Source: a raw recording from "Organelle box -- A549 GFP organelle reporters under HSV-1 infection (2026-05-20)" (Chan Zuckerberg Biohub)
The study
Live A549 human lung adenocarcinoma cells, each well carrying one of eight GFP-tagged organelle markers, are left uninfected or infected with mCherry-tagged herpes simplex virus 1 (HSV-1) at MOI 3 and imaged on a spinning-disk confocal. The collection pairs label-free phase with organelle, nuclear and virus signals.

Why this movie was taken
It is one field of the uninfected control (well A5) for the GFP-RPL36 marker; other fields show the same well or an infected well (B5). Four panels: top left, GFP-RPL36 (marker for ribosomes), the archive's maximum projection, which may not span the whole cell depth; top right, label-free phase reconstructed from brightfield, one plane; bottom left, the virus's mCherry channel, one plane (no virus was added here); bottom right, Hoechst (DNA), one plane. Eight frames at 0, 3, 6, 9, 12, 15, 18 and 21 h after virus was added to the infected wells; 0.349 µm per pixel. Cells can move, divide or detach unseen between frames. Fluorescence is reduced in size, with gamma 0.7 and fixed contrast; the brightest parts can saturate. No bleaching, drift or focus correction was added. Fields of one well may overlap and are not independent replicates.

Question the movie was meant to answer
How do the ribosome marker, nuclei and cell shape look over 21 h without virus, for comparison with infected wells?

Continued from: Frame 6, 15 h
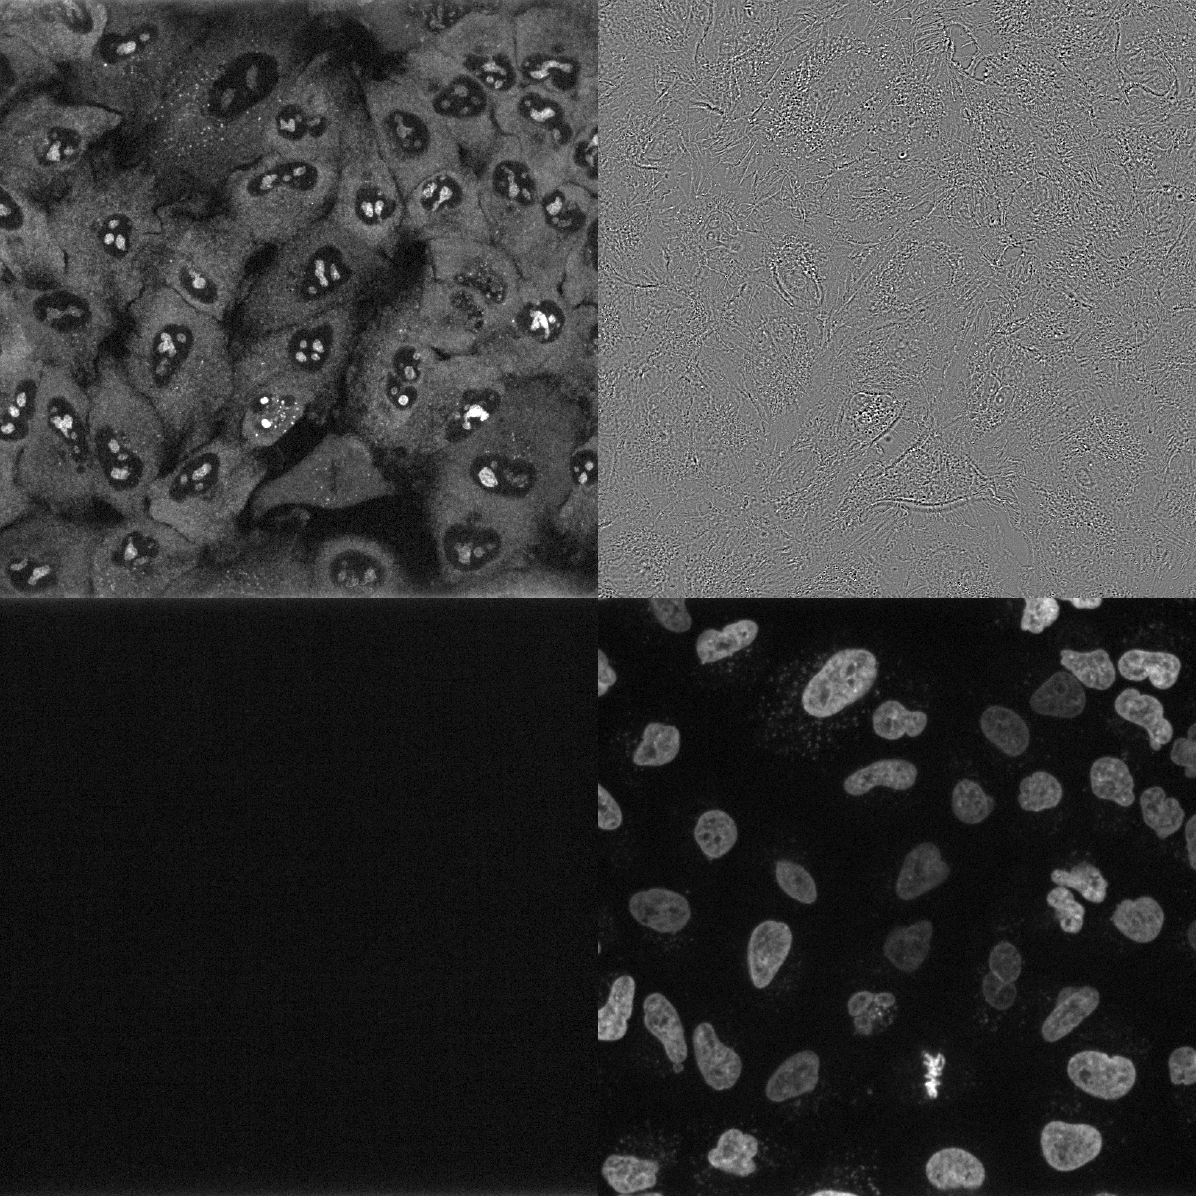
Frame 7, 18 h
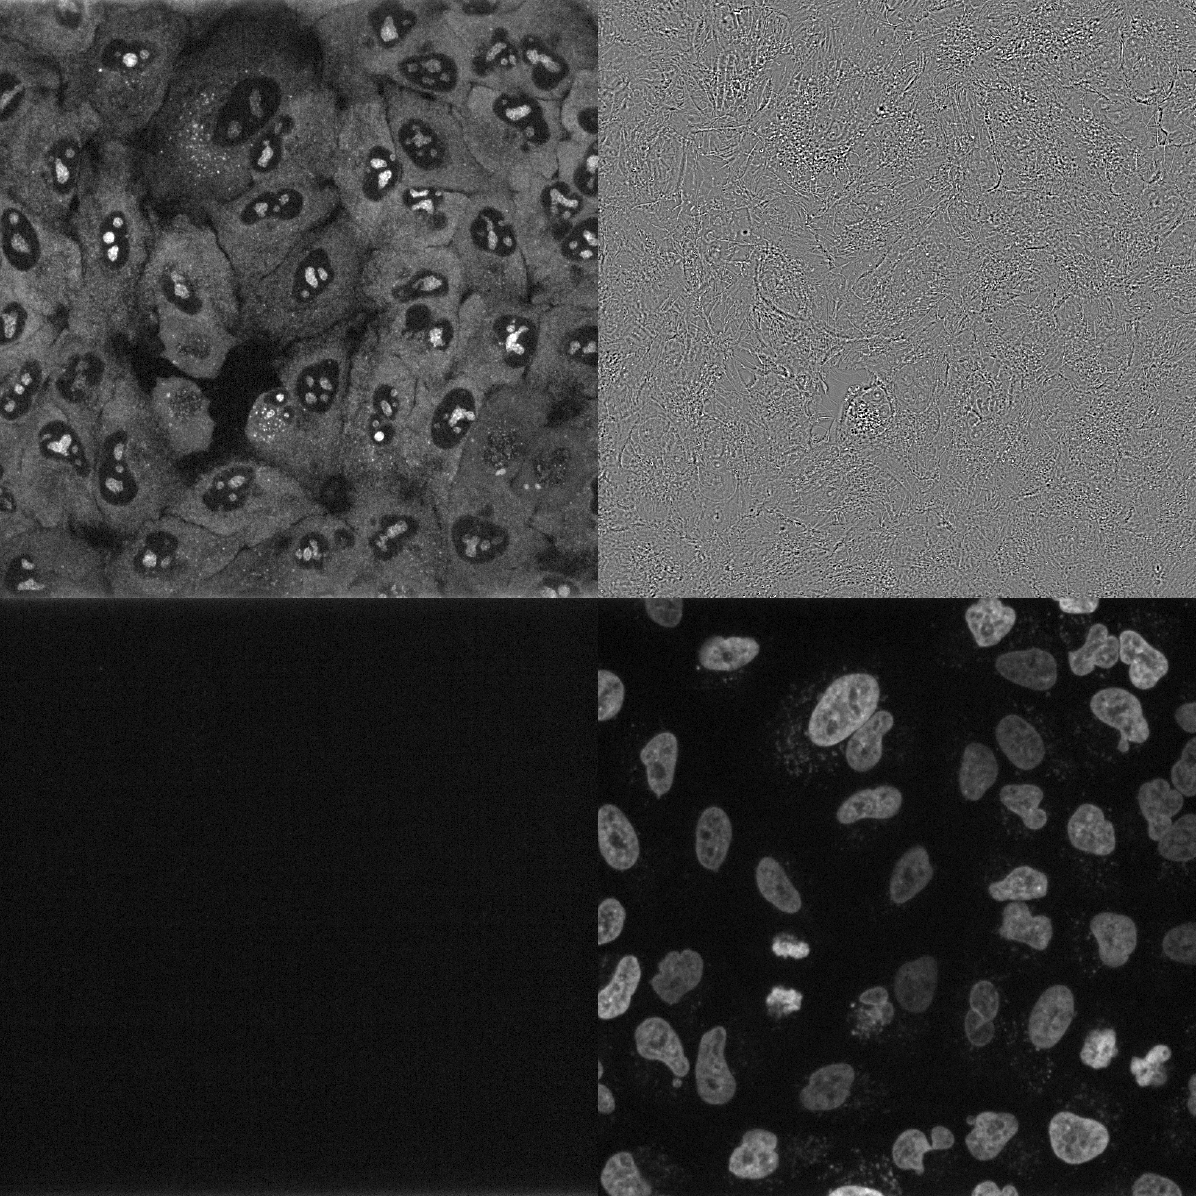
A cell left of the micronucleated one is finishing mitosis, the first separation caught directly. Two compact, roughly parallel DNA masses sit in what look like two daughter cells. GFP-RPL36 fills both and is only partly reduced over the DNA, with fine granules there and no nucleolus, so this is probably telophase, with chromatin shutting out much of the marker before nuclei expand and nucleoli recover. Its rounding has probably opened the gap beside it.

Other divisions show the next steps. At lower right, two lobed, compact nuclei replace one, with dim, granular marker inside and a few bright foci nearby that may be nucleolar material not yet re-imported. The pair higher on the right, scattered in marker at 15 h, now has compact nucleoli, so rebuilding took 3 h or less. The metaphase cell at 15 h has probably divided too, closing the gap there: two nuclei lie near the bottom, one with a body about 6 to 7 µm across joined by a thin neck, which looks more like a large nuclear lobe than a single lost chromosome.

A boundary now runs between the upper pair's nuclei, so they are separate daughter cells. The micronucleated cell remains rounded with bright foci. The mCherry channel stays dark.

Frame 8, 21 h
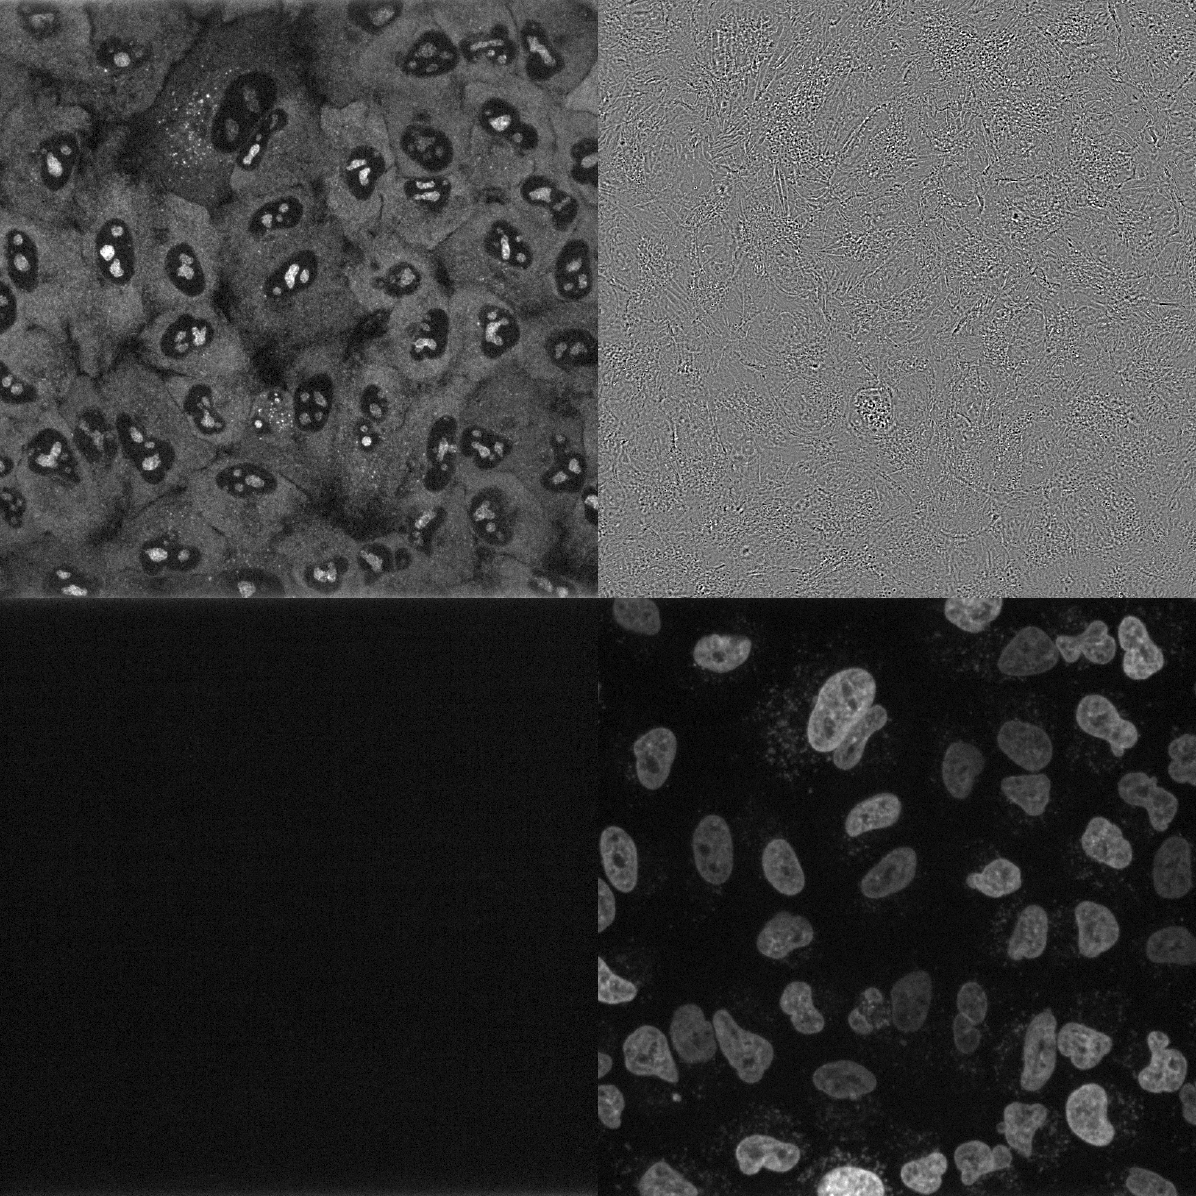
The telophase pair has returned to interphase, which ties nuclear rebuilding to daughters tracked from a directly seen division. Within 3 h their chromatin has spread to nearly three times its area, in two nuclei that exclude GFP-RPL36 again and contain bright, coalesced nucleoli, consistent with restored import and ribosome assembly. Both daughters have spread and closed the gap beside them. The lower right pair, already slightly further on at 18 h, has followed: its dim, granular marker is now compact nucleoli, with lobing still clear in at least one nucleus. No mitotic figure is visible now, though one frame of so few cells cannot show that division has slowed.

The micronucleated cell no longer stands out in GFP cytoplasm and has fewer bright foci, but phase still shows a distinct, coarsely granular round cell, its granular area about half that at 12 h, so it is shrinking rather than simply covered. A large upper cell has faint cytoplasm with puncta in both GFP and Hoechst, perhaps lysosomes; weaker Hoechst puncta have become common in other cells too.

With mCherry still dark, this control shows that scattered nucleoli, lobed nuclei and brief gaps arise without virus, mostly through division.

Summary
These uninfected A549 cells kept growing, dividing and rebuilding their ribosome factories for 21 h. In interphase, GFP-RPL36 fills the cytoplasm, where ribosomes translate, and concentrates in nucleoli, where large subunits are known to assemble; the surrounding nucleoplasm holds little. Mitosis interrupts this arrangement. Cells with metaphase-like plates at 6, 12 and 15 h had marker throughout, reduced by about a quarter over the chromosomes, and no distinct nucleoli; a probable prophase (12 h) and telophase (18 h) were also caught. Young nuclei then showed dim or scattered foci, which gathered into compact nucleoli within one 3 h interval (clearest from 12 to 15, 15 to 18 and 18 to 21 h). Scattered material probably gathers around rDNA as transcription resumes.

The spread, gapped cells of 0 h became a nearly continuous layer, bare area falling from over a third to a few percent or less. Nuclei in view rose from about 19 to roughly 50; the 14 or so divisions recognised explain under half of that, so incoming cells and missed divisions must supply the rest. Gaps near mitotic cells closed as neighbours or daughters spread. A micronucleated cell, and a cell whose nucleus is split into abutting bodies, persisted throughout without dividing visibly.

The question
For this field, the movie answers clearly. Without virus, GFP-RPL36 stays in nucleoli and cytoplasm at every time, departing mainly around division (0, 3, 6, 9, 12, 15 and 18 h all hold mitotic or newborn cells). Nuclei stay mostly interphase with DNA-poor nucleolar gaps, though lobed forms are common later (15 to 21 h). Cells stay attached and spread, packing together by 21 h, and mCherry stays dark.

As a comparison with infection this field alone answers only partly. Perinuclear cytoplasmic marker fell about a fifth, nearly all by 9 h, and three other fields of the well fell about 8 to 35% by 21 h; spreading and thinning could explain an early fall that then levels off, with bleaching or lower expression as alternatives. In two infected fields of the same experiment it fell by just over half, mCherry was plain by 12 h, cells drew back from much of the surface, and nucleus and cytoplasm lost much of their marker contrast. Infected cells therefore need time-matched controls, and fields of one well are not replicates.

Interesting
First, irregular nuclear outlines rose here from about 4 of 40 scored (0 to 6 h) to 20 of 79 (15 to 21 h), counting nuclei again in each frame, but little in three other control fields (12 of 115 to 24 of 168). Newborn nuclei are often lobed, so more recent divisions may explain much of it; imperfect segregation through A549 instability, or Hoechst and light damage, is possible. SiR-Hoechst dyes with light do disturb segregation in other human cells (PMC10509460). I am moderately sure of the lobing, unsure of its cause. Film histone-tagged cells every few minutes, with and without Hoechst, and score lagging chromosomes.

Second, the micronucleated cell keeps bright GFP-RPL36 foci from 0 to 21 h, fewer late, while its granular body shrinks to about half between 12 and 21 h. They could be nucleolar remnants in micronuclei, or aggregates in a slowly dying cell. Persistence is clear, identity uncertain. Stain for fibrillarin, lamin and rDNA, label new RNA, and test caspase activity.

Third, a large upper cell with a big nucleus and faint cytoplasm showed no visible division from 6 to 21 h, while puncta in the GFP and Hoechst channels became prominent. Hoechst puncta also multiplied across this field and the other control fields, so they are partly a general effect of time in dye or culture. The cell may be polyploid or senescent, with lysosomes holding dye or autofluorescent material; dye-stained mitochondrial DNA is an alternative for the Hoechst puncta. This is tentative. Measure DNA content, LAMP1, mitochondrial DNA, p21 and unstained autofluorescence.

